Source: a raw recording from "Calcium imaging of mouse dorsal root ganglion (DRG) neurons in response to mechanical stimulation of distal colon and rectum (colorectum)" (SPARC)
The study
The authors harvest mouse colorectum, spinal nerves and DRGs (T12 to S1) together, keep them in 32–34°C Krebs solution, and stimulate the colorectum by distension, mucosal shear and then chemicals, to characterise colorectal sensory neurons and where they lie among the ganglia.

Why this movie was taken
It is one of many routine recordings, not chosen for what it shows. It films the L5 DRG of a female mouse (25.1 weeks, saline group). VGLUT2 neurons express GCaMP6f (brighter when calcium rises); only a small share of a ganglion's neurons serve the colon. The stimulus, read from the file name, is probably graded distension (15 to 60 mmHg); onset times are not recorded. Top: widefield fluorescence, reduced in size. Bottom: the same field, aligned, showing each spot's rise over baseline relative to its surroundings (black none, white 4%), lightly smoothed; it hides field-wide changes, and focus shifts, movement or debris can light it up. Rings or crescents when tissue shifts are probably dust. 175 frames, one in 12 of 2100, so brief events can be missed. No time stamps (complete recordings last about 30 to 35 s); scale not recorded.

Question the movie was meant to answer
Do any neurons in this ganglion change calcium during the recording, and if so which, when and for how long?

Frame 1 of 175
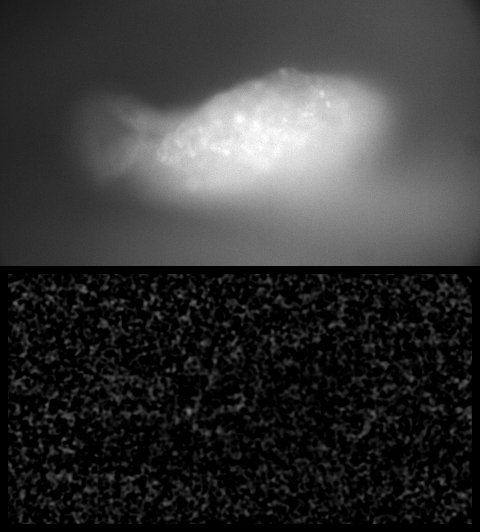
The L5 ganglion holds the cell bodies of sensory neurons whose axons run out to peripheral tissue and in to the spinal cord. When a wall-stretch receptor opens in the colorectum, spikes travel up the afferent and may invade the soma, where voltage-gated channels admit calcium; GCaMP6f then brightens and outlasts the spikes, since calcium must be pumped out and the sensor must release it. VGLUT2 marks glutamatergic neurons, the great majority of DRG cells, so most of the glowing somata here probably serve skin, muscle or joints. Distension, if that is the stimulus, should recruit few of them: L5 is known to supply little of the mouse colon, which is fed mainly from thoracolumbar and lumbosacral (L6–S1) ganglia.

At the start the ganglion appears at rest. Rounded somata crowd its surface, sharpest toward the narrow end where it tapers into a fainter nerve or root, while deeper cells merge into a diffuse glow. The brighter somata may simply express more sensor or hold higher resting calcium; brightness alone is not firing. In the rise map, no soma stands clear of the speckle, which is as strong outside the ganglion as within it; one faint spot near the narrow end is too weak to call a response.

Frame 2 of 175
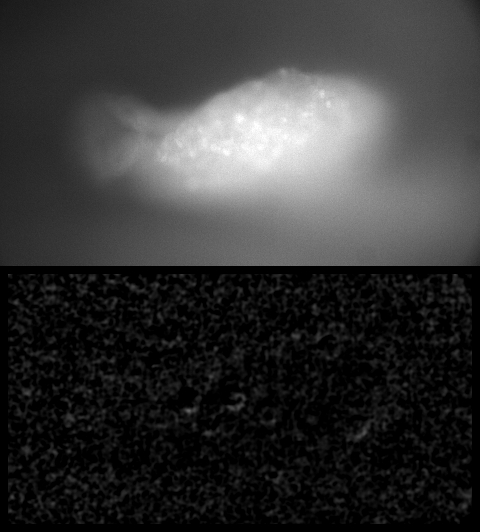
The ganglion still looks at rest: no soma shows a calcium rise I would trust, and the same bright cell bodies keep their relative brightness over this step of roughly 0.2 s. Three faint marks stand slightly above the speckle: the spot near the narrow end, a crescent mid-ganglion, and a short streak along the blurred flank of the broad end. A soma invaded by spikes should fill as a disc, because calcium entering through its membrane channels spreads into the cytoplasm, where GCaMP6f sits. Instead, the marks are thin rims beside dark patches, as expected if the tissue lies slightly off the position used as baseline, so that fixed dust in the light path no longer cancels.

That makes the narrow-end spot from the first note more likely a dust rim than a weak response. The ganglion itself does not move between these two frames, so nothing here marks the start of a colorectal distension.

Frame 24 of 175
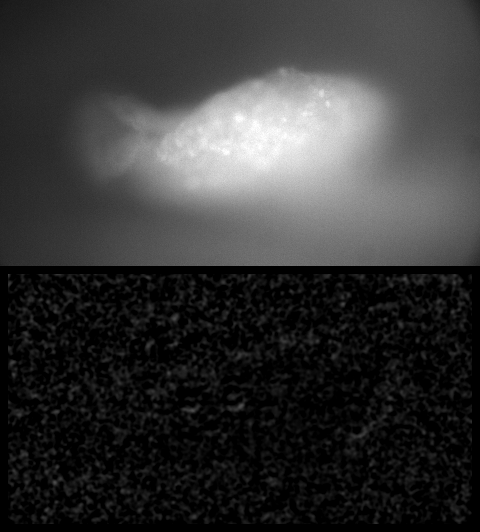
The ganglion stays quiet for about 4 s more: no soma brightens as a filled disc, and the surface cell bodies keep their relative brightness. The tissue also holds still, with no detectable shift over the whole interval. The same three marks persist beside the narrow end, mid-ganglion and along the broad flank, steady apart from noise. A soma driven by a spike train should instead rise quickly as calcium enters, then dim more slowly as pumps clear it. Lasting rims with dark neighbours fit dust seen from a constant position slightly off the baseline one.

This stillness suggests the colorectum has not yet been stretched, though a distension that does not pull on the nerve would look the same. The silence is fairly informative for well-focused somata: in this kind of preparation a single spike usually raises GCaMP6f by more than 3% and takes 1–2 s to clear (PMC6513768). Deeper somata, lost in blur, could still fire unseen.

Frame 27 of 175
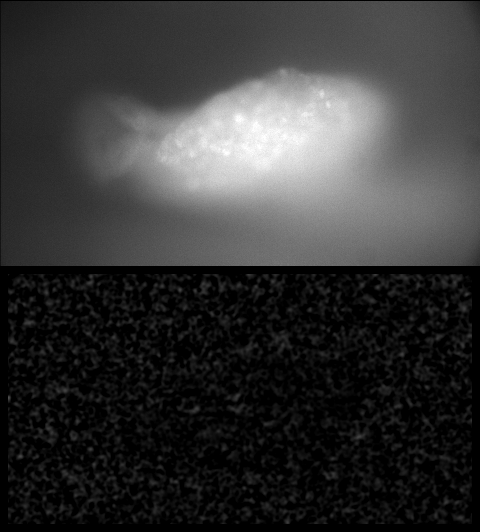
The ganglion is pulled to a new position during this roughly 0.6 s, the first movement of the recording, while its neurons stay quiet. The shift takes about 0.4 s, equals about an eighth of the width of the largest bright soma, and leaves a thin empty border along two sides of the aligned frame. No soma brightens as a filled disc, and nothing in the rise map exceeds the flicker seen outside the tissue.

The three earlier marks weaken together as the tissue moves. Separate neurons would be unlikely to lose their signal in step, and a soma filled with calcium needs 1–2 s to clear (PMC6513768), so dust coming closer to its baseline alignment explains this better. An abrupt shift after some 5 s of stillness is what a first distension step would produce if the filling colorectum tugs on the attached nerve. A bath disturbance could do the same, and the pressure is not recorded, so this onset is a probable one only.

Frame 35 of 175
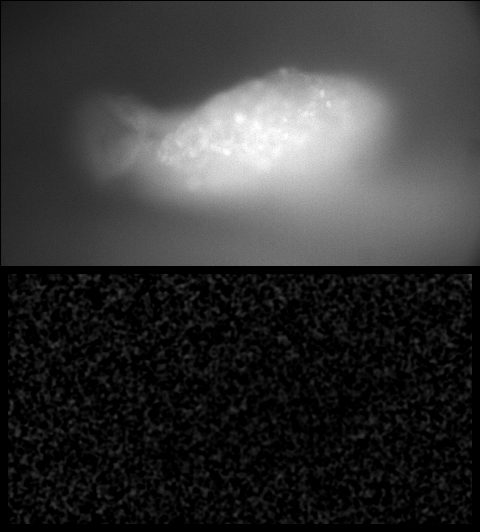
The ganglion holds its new position for another 1.5 s or so, and its neurons remain quiet: no soma fills with calcium, and the surface cell bodies keep their relative brightness. The three marks followed since the start, at the narrow end, mid-ganglion and broad flank, fade unevenly and are now lost in the speckle. A faint line along the ganglion's upper border also shows briefly early in this interval and goes. A border has no reason to raise its calcium as a line, but a bright edge would produce one as the tissue shifts.

The simplest reading is that the displaced ganglion now lies near the position the baseline represents, so dust and edges cancel. A pull that begins abruptly and is then held suits a maintained distension step better than free sway. If so, the stretch recruits no visible neuron here. A low first step of 15 mmHg would leave high-threshold afferents silent, and the few L5 colorectal afferents recorded in other work were all high-threshold (PMC6513768).

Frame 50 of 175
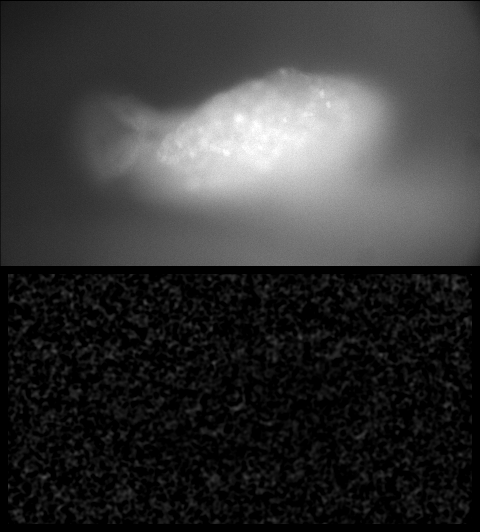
The ganglion stays displaced for most of this roughly 3 s, creeping slightly further, then slips partly back over the last two sampled frames; its neurons stay quiet throughout. No soma fills with calcium as a disc, and the brighter surface cell bodies keep their relative brightness. For most of the interval nothing in the ganglion exceeds the speckle that also covers the empty bath.

As the tissue slips back, a faint crescent returns mid-ganglion, beside the brightest somata, with a weaker fleck along the broad flank. Both lie where the early marks were, as expected if the ganglion is returning toward its starting position and the same dust rims reappear. The displacement lasted some 4.5–5 s, close to the 5 s steps this laboratory uses for graded distension (PMC6513768), so this was probably the first step and its release. The slow creep would suit tissue yielding under a steady pull. Neither the stretch nor its release recruits a visible neuron, which fits the sparse colonic supply to L5.

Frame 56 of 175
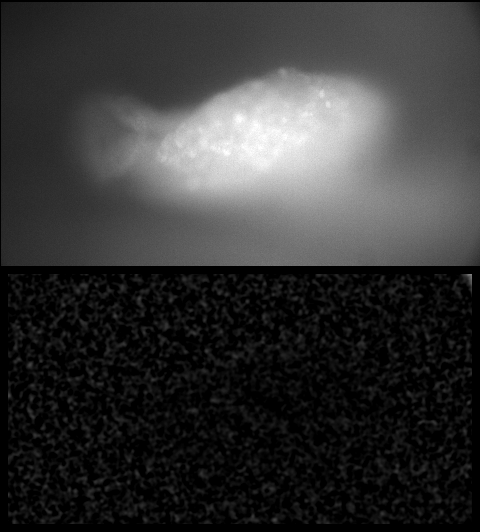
The ganglion rests near its earlier position for about a second, then is pulled away again at the very end, and its neurons stay quiet: no soma brightens as a filled disc. The mid-ganglion crescent and the fleck on the broad flank last roughly half a second, then sink into the speckle, while a short bar nearer the narrow end stands out weakly and fades in turn. By the last frame all three are gone or nearly so.

The crescent outlasted a sampled frame without spreading across a soma, so duration alone is a poor test for a neuron here. The bar is the lower rim of the same dust mark seen near the narrow end at the start. In the last frame the alignment border widens within a single sampled step and a glow appears in the empty corner, so the ganglion is displaced further than before. The pause between the two displacements is about 1.5 s. A second, stronger distension step is the likeliest cause, though no pressure trace confirms it.

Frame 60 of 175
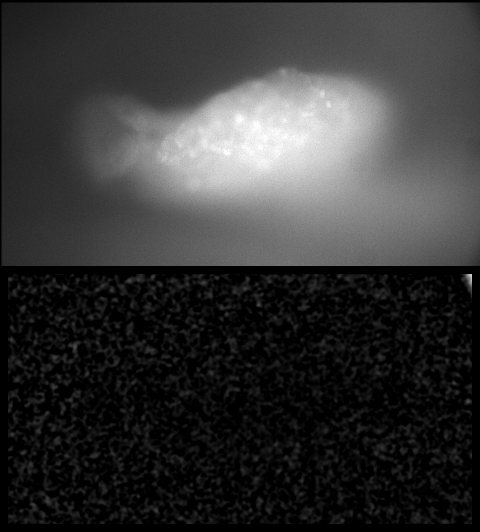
The ganglion is held in its new position for roughly another 0.7 s, and its neurons give no visible answer: no soma fills with calcium, the surface cell bodies keep their relative brightness, and the mid-ganglion crescent, bar and flank fleck do not return. The speckle is weaker over the ganglion than over the dim bath, so noise is not what hides a moderate response here. Dilution could, because out-of-focus light from deeper neurons adds to each soma's baseline and shrinks its fractional rise.

The glow in the empty corner, well outside the tissue, grows while the ganglion stays blank, so the tissue has moved slightly further; it now lies about a quarter of a large soma's width from where it started. A second recording of the same ganglion shifts at the same point, which random sway or a knocked bath would not do. The movement therefore probably follows the programmed stimulus, a second pressure step tugging through the nerve. A high-threshold afferent might fire at this step, but none shows.

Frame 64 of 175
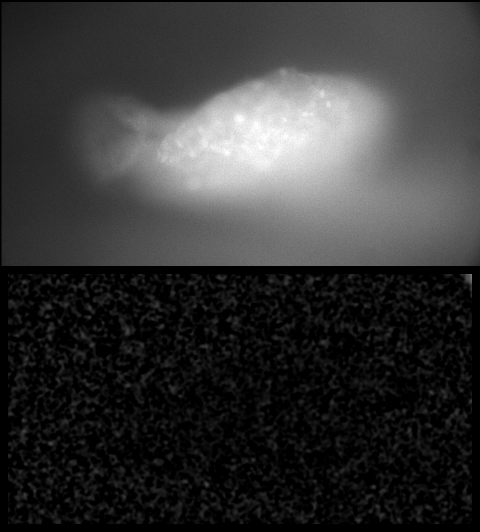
The ganglion's neurons stay quiet for roughly another 0.7 s: no soma fills with calcium, and the surface cell bodies keep their relative brightness. A few faint streaks near the narrow end and its attached nerve are no stronger than the flicker elsewhere, so they are not evidence of activity in somata or axons.

The glow in the empty corner, which marks displacement, weakens over the interval as the ganglion gives back a small part of its last shift, less than a tenth of a large soma's width. Most of the displacement is held, so this is a slight relaxation within a maintained pull, not a return to rest. The colorectal wall or the nerve may be yielding a little under steady pressure, but that is a guess. An afferent that keeps firing during stretch should still be driven now; no visible soma is.

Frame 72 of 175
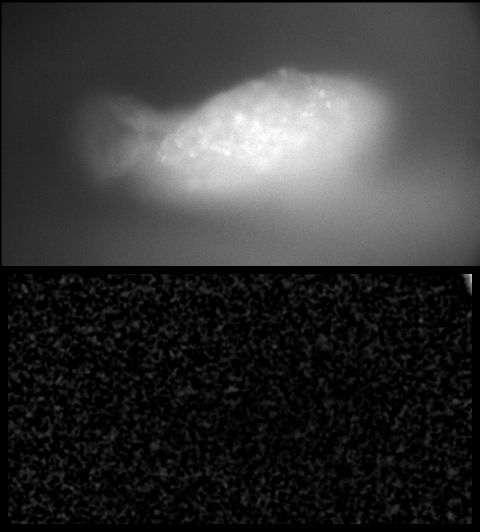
The ganglion's neurons stay quiet for roughly another 1.5 s: no soma fills with calcium, and the surface cell bodies keep their relative brightness. A faint fleck appears beside the brightest mid-ganglion soma late in the interval. It barely exceeds the speckle and does not fill the cell, and it sits on the upper rim of the dust mark whose lower rim glowed at the start. Opposite rims lighting for opposite displacements is what fixed dust would do, and a real transient should strengthen and spread across the soma.

The ganglion remains displaced throughout and shifts very slightly further in the second half, as the growing corner glow also shows. It has now been held for more than 3 s, which suits a maintained distension step better than sway from bath movement. The held pull has no visible neural counterpart in this ganglion.

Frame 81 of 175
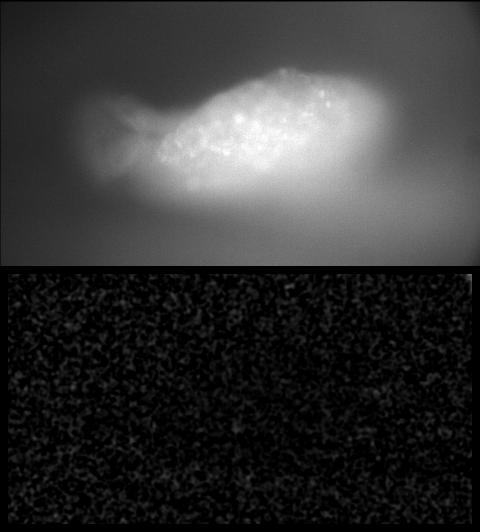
The ganglion stays displaced for most of this 1.5 s or so, then drops partly back within one sampled frame at the end; no soma responds convincingly to either state. The fleck beside the brightest mid-ganglion soma lingers for several sampled frames, then sinks into the speckle without strengthening or spreading, so it fails the test I set for a real transient.

The corner glow falls and the empty border thins together in the last two sampled frames, so the ganglion is released. This displacement lasted about 25 sampled frames, or 5 s, matching the first and matching the 5 s distension steps used by this laboratory (PMC6513768). Release of a second pressure step is therefore the likely cause. In the final frame a very faint spot shows mid-ganglion, on the blurred-flank side of the bright somata, too weak to judge yet.

Nearly half the recording has now passed without a convincing response. That fits L5's sparse colonic supply, but colonic neurons lying deep would look the same.

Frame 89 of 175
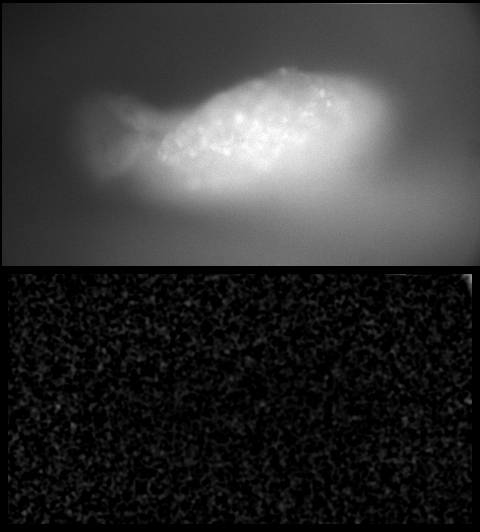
One weak candidate response appears while the ganglion is released from its second displacement. A small, soft spot lies mid-ganglion, on the blurred-flank side of a bright row of somata. Faint from the moment of release, it dips, is clearest after about a second, and is gone by the end, lasting some 1.4 s in all. It is filled and roughly the size of a soma, and its duration would suit a brief calcium transient in a slightly buried neuron, with scattered light diluting its rise.

It rises only 0.5–0.8% above its surroundings, however, whereas one spike usually gives more than 3% in focused somata (PMC6513768), and random peaks elsewhere in the ganglion are as prominent against their own noise. It also lies beside a dust rim and spans just the interval between two displacements, so neuron and movement cannot be told apart. In the last sampled frame the ganglion is pulled away again, about 1.6 s after the release. A third distension step is the likely cause. A recurrence independent of movement would favour a neuron.

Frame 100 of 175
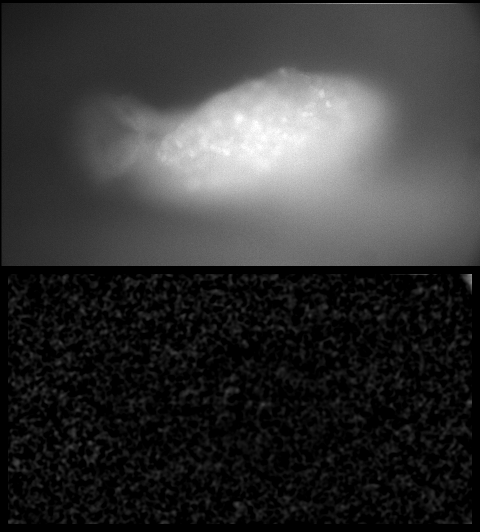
The ganglion is held displaced for the whole of this roughly 2 s, and its neurons remain quiet: no soma fills with calcium, and the surface cell bodies keep their relative brightness. Around the middle of the interval, two faint arcs emerge, one beside the brightest mid-ganglion soma and one between it and the narrow end. They waver and are still weakly present at the end. Each is a rim bordering a dark patch, not a disc, and each is the upper half of a ring whose lower half glowed at the start.

Two neurons driven by one stimulus could respond together, but calcium should then spread through each soma. Fixed dust exposed by the displaced tissue explains the arcs better. The shift is slightly larger than the last one and shows no slow sway, as expected if a third, higher distension step is pulling on the nerve. High-threshold afferents, the only colorectal class recorded in L5 in other work (PMC6513768), should be driven by such pressure, yet none shows. The soft spot from the last note makes no clear return, so it gains no support as a neuron.

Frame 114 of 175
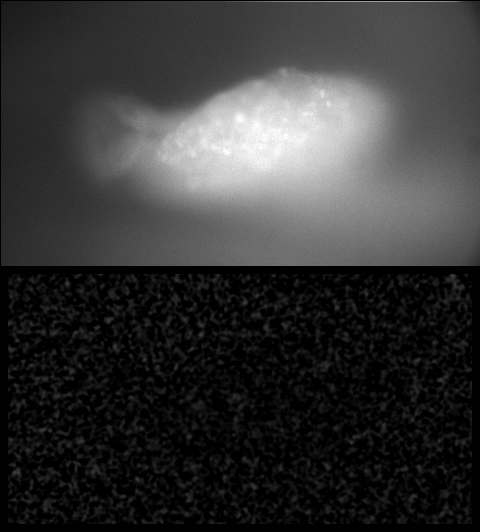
The ganglion is released again late in this roughly 2.5 s, and its neurons stay quiet before and after: no soma fills with calcium, and the surface cell bodies keep their relative brightness. The arc beside the brightest mid-ganglion soma and the short bar toward the narrow end come and go with noise. The bar is clearest late in the interval, then falls back to about the speckle within some 0.4 s, and the arc has gone as well.

The glow in the empty corner nearly disappears over the same step and the alignment border thins, so the ganglion has slipped back toward its resting position. Tissue movement explains marks inside and outside the ganglion vanishing together; calcium clearance in two neurons would not remove the corner glow. This displacement lasted close to 5 s, like the two before it, so a third distension step has probably just ended. The soft spot seen after the previous release does not clearly return after this one. About two-thirds through, no colonic afferent has been identified.

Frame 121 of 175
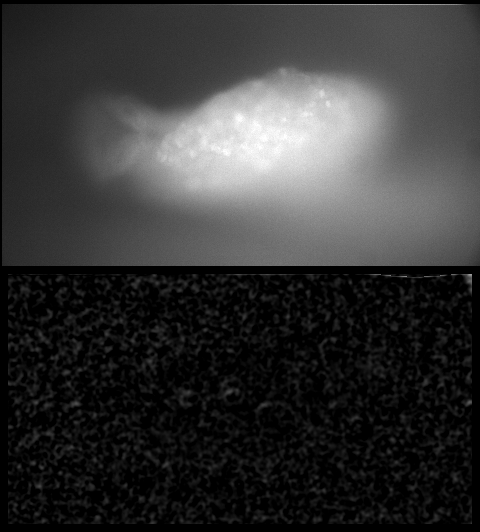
The ganglion's neurons stay quiet for about 1.3 s more, but the tissue is abruptly displaced at the end. Until then it rests near its released position, with at most faint traces of the mid-ganglion marks. Then, within one sampled frame, about 0.2 s, the alignment border widens, a line and a corner glow appear outside the tissue, and a ring, a broad arc and a hooked line emerge together across the ganglion.

These are not calcium-filled somata: they are hollow, and the ring and arc are about twice as wide as even the largest bright cell bodies. Dust fixed in the light path would look like this once alignment follows the moving tissue.

This is the largest shift so far, nearly half the width of a large soma, and it comes about 6.5 s after the last onset, the same spacing as before. A fourth, highest distension step tugging on the nerve is the likely cause. It should be the strongest stimulus for a high-threshold afferent, so the next seconds matter most for finding one.

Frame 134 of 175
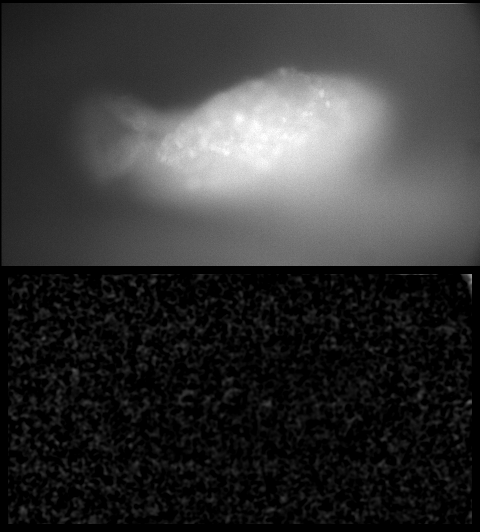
The ganglion's neurons give no visible answer to the largest displacement. For roughly 2.4 s afterwards no soma fills with calcium, and the surface cell bodies keep their relative brightness. A stretch-driven afferent that fired into its soma should have shown by now, because single spikes usually raise GCaMP6f by more than 3% in this kind of preparation (PMC6513768). Either no visible neuron here serves the stretched colorectum, or those that do lie too deep.

The tissue does not recover: after a brief overshoot lasting one or two sampled frames it settles at a steady displacement, about a third of a large soma's width from its starting position. The hooked line fades while the broad arc and the two smaller mid-ganglion arcs persist as hollow rims, wavering with noise. An overshoot followed by a plateau suits a pressure step that is applied quickly and then held. A gut twitch would more likely relax, and this laboratory's published bath solution contained nifedipine, which quiets gut muscle (PMC6513768).

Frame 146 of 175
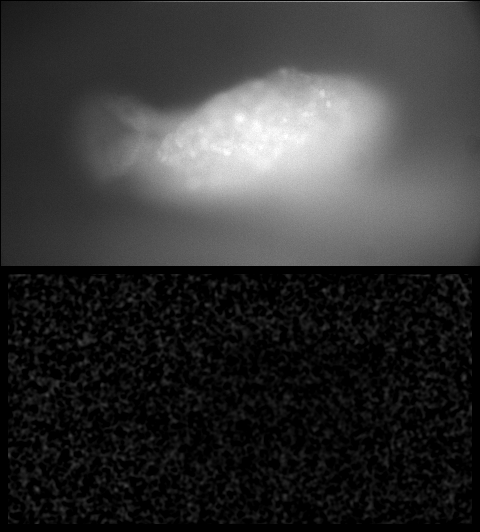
The ganglion stays displaced for most of another 2.2 s, then is released within one sampled frame, and its neurons answer neither. No soma fills with calcium, and the surface cell bodies keep their relative brightness. The mid-ganglion arc and bar persist as hollow rims for most of this time. The bar briefly looks like a compact spot, but next to a dark patch and within the outline of the same ring, so it is no better a candidate for a neuron.

At the end both marks and the corner glow vanish and the alignment border thins. The ganglion held its displacement steadily for about 25 sampled frames, or 5 s, before this sudden release, the fourth such cycle. That is the pattern of graded distension as this laboratory applies it, in four 5 s steps (PMC6513768), and it leaves little room for slow settling or a gut twitch. Neither the probable highest step nor its release recruits a visible neuron.

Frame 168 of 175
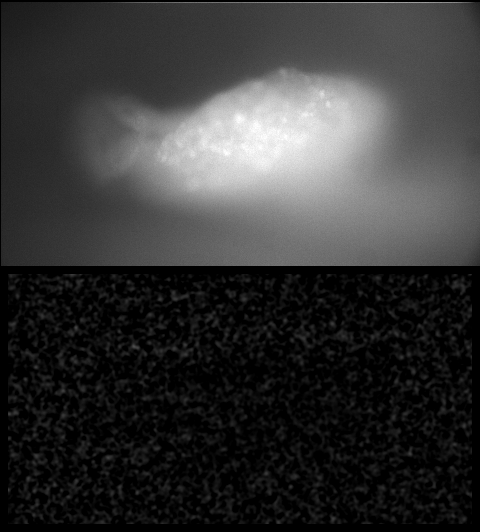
The ganglion's neurons stay quiet for roughly another 4 s, without even a clear motion mark among the somata. No cell body fills with calcium, the surface somata keep their relative brightness, and the mid-ganglion arc and bar do not return. The faint flecks over the nerve side last no longer than the surrounding flicker, so they are not activity in axons.

No fifth displacement comes, although the pauses between the earlier ones lasted only about 1.5 s, so the series of probable distension steps has ended. The ganglion does not go all the way back to where it began: it stays offset by about a seventh of a large soma's width, as if the nerve or gut had been drawn slightly and had not recoiled.

This quiet makes a delayed or after-discharge response unlikely in any well-focused neuron. With the recording nearly over, no colonic afferent has been identified. That fits L5's sparse colonic supply, but steady firing throughout would be absorbed into the baseline, and deep neurons would still escape notice.

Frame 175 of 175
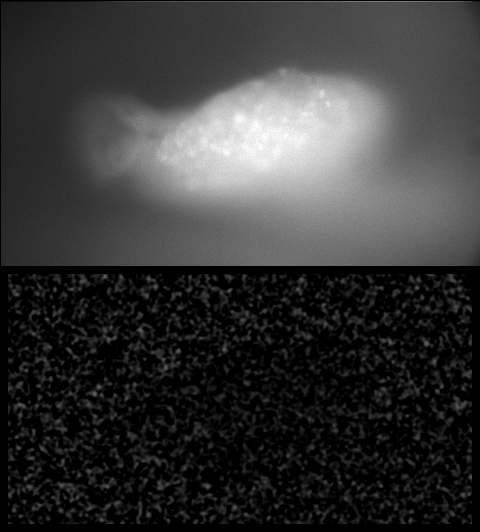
The ganglion's neurons end the recording as quiet as they began: over this last 1.3 s or so no soma fills with calcium, and the surface cell bodies keep their relative brightness. The speckle strengthens abruptly in the final frame, but over bath, nerve and ganglion alike, so it is noise, perhaps because smoothing has fewer frames to average at the end. It is not a late burst of firing.

To answer the movie's question, no neuron shows a convincing calcium change. The one weak candidate, the soft mid-ganglion spot about halfway through, lasted some 1.4 s, rose less than 1% above its surroundings and never clearly recurred. The other marks fit dust exposed by tissue movement. That movement came as four held displacements of about 5 s, probably the four distension steps, so the silence very likely spans the whole stimulus series. This agrees with L5's sparse colonic supply, since only 0.9% of colorectal afferents recorded in other work lay there (PMC6513768). Neurons lying deep, out of focus, could still have fired unseen.

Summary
The L5 ganglion houses sensory neurons whose axons link peripheral tissue to the spinal cord. If colorectal stretch drives spikes into a soma, calcium enters through voltage-gated channels and GCaMP6f brightens until pumps clear it. Nothing here did so convincingly. Times are approximate, assuming about 35 s in total.

The ganglion lay still for the first 5 s, then was displaced and released four times: frames 25–48, 56–80, 89–112 and 121–145. Each displacement was held for about 5 s and followed by a pause of about 1.5 s, and each carried the tissue further from its start. This laboratory applies graded distension in four 5 s steps, 15 to 60 mmHg (PMC6513768). A second recording of the same ganglion moves at nearly the same frames, and an L6 distension recording repeats the rhythm at another offset, while a mucosal-shear recording shows one long shift instead. The movements therefore very probably mark the distension steps, transmitted through the attached nerve. The crescents, arcs and rings are fixed dust: they recur at the same places in the second recording, and opposite rims light as the tissue moves to either side of its baseline position. After frame 146 the ganglion stayed quiet, slightly offset from where it began.

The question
No neuron showed a convincing calcium change at any time, including during all four probable distension steps. The movie answers this well for focused surface somata and poorly for deep ones. Frames 1, 50, 72 and 175 show the same somata with similar relative brightness and no filled disc in the rise map. Brief rises of about 2% added artificially to single somata were mostly recovered, those of 1% were not. Single spikes usually give more than 3% in this kind of preparation and last 1–2 s (PMC6513768), so sampling one frame in 12 should miss few of them. The soft spot at frames 81–88 (about 16–18 s) is the only weak candidate; it rose less than 1% and spans the pause between two displacements. Mean brightness over the ganglion changed by less than 1%, so no widespread response is hidden. Steady firing, deep neurons and the saturated cores of a few of the brightest somata remain uncertain. Silence fits other work, in which only 0.9% of 791 colorectal afferents lay in L5, all of them high-threshold (PMC6513768).

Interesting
1. The ganglion's movement probably carries a record of the stimulus whose times were not saved. The four displacements are certain; their link to pressure is a strong inference. Recording pressure with the camera clock, then repeating after slackening or cutting the nerve, would test it. Gut contraction is a less likely source, because this laboratory's published bath solution contained nifedipine.

2. Many visible somata stayed silent although the ganglion itself was repeatedly tugged by up to nearly half the width of a large soma. This suggests that mild movement of the ganglion does not excite its somata, although many DRG neurons express mechanosensitive channels such as Piezo2. I am fairly sure of the silence for focused cells, and unsure of its meaning. Measured nerve tugs and a final high-potassium pulse to prove responsiveness would help.

3. Some somata, including a small cluster toward the broad end, stayed brighter than their neighbours throughout. They could express more sensor, hold higher resting calcium or fire steadily; focus depth could also contribute. The difference is clear, its cause unknown. Excitation near GCaMP's calcium-insensitive wavelength, followed by tetrodotoxin and then ionomycin calibration, could separate these.

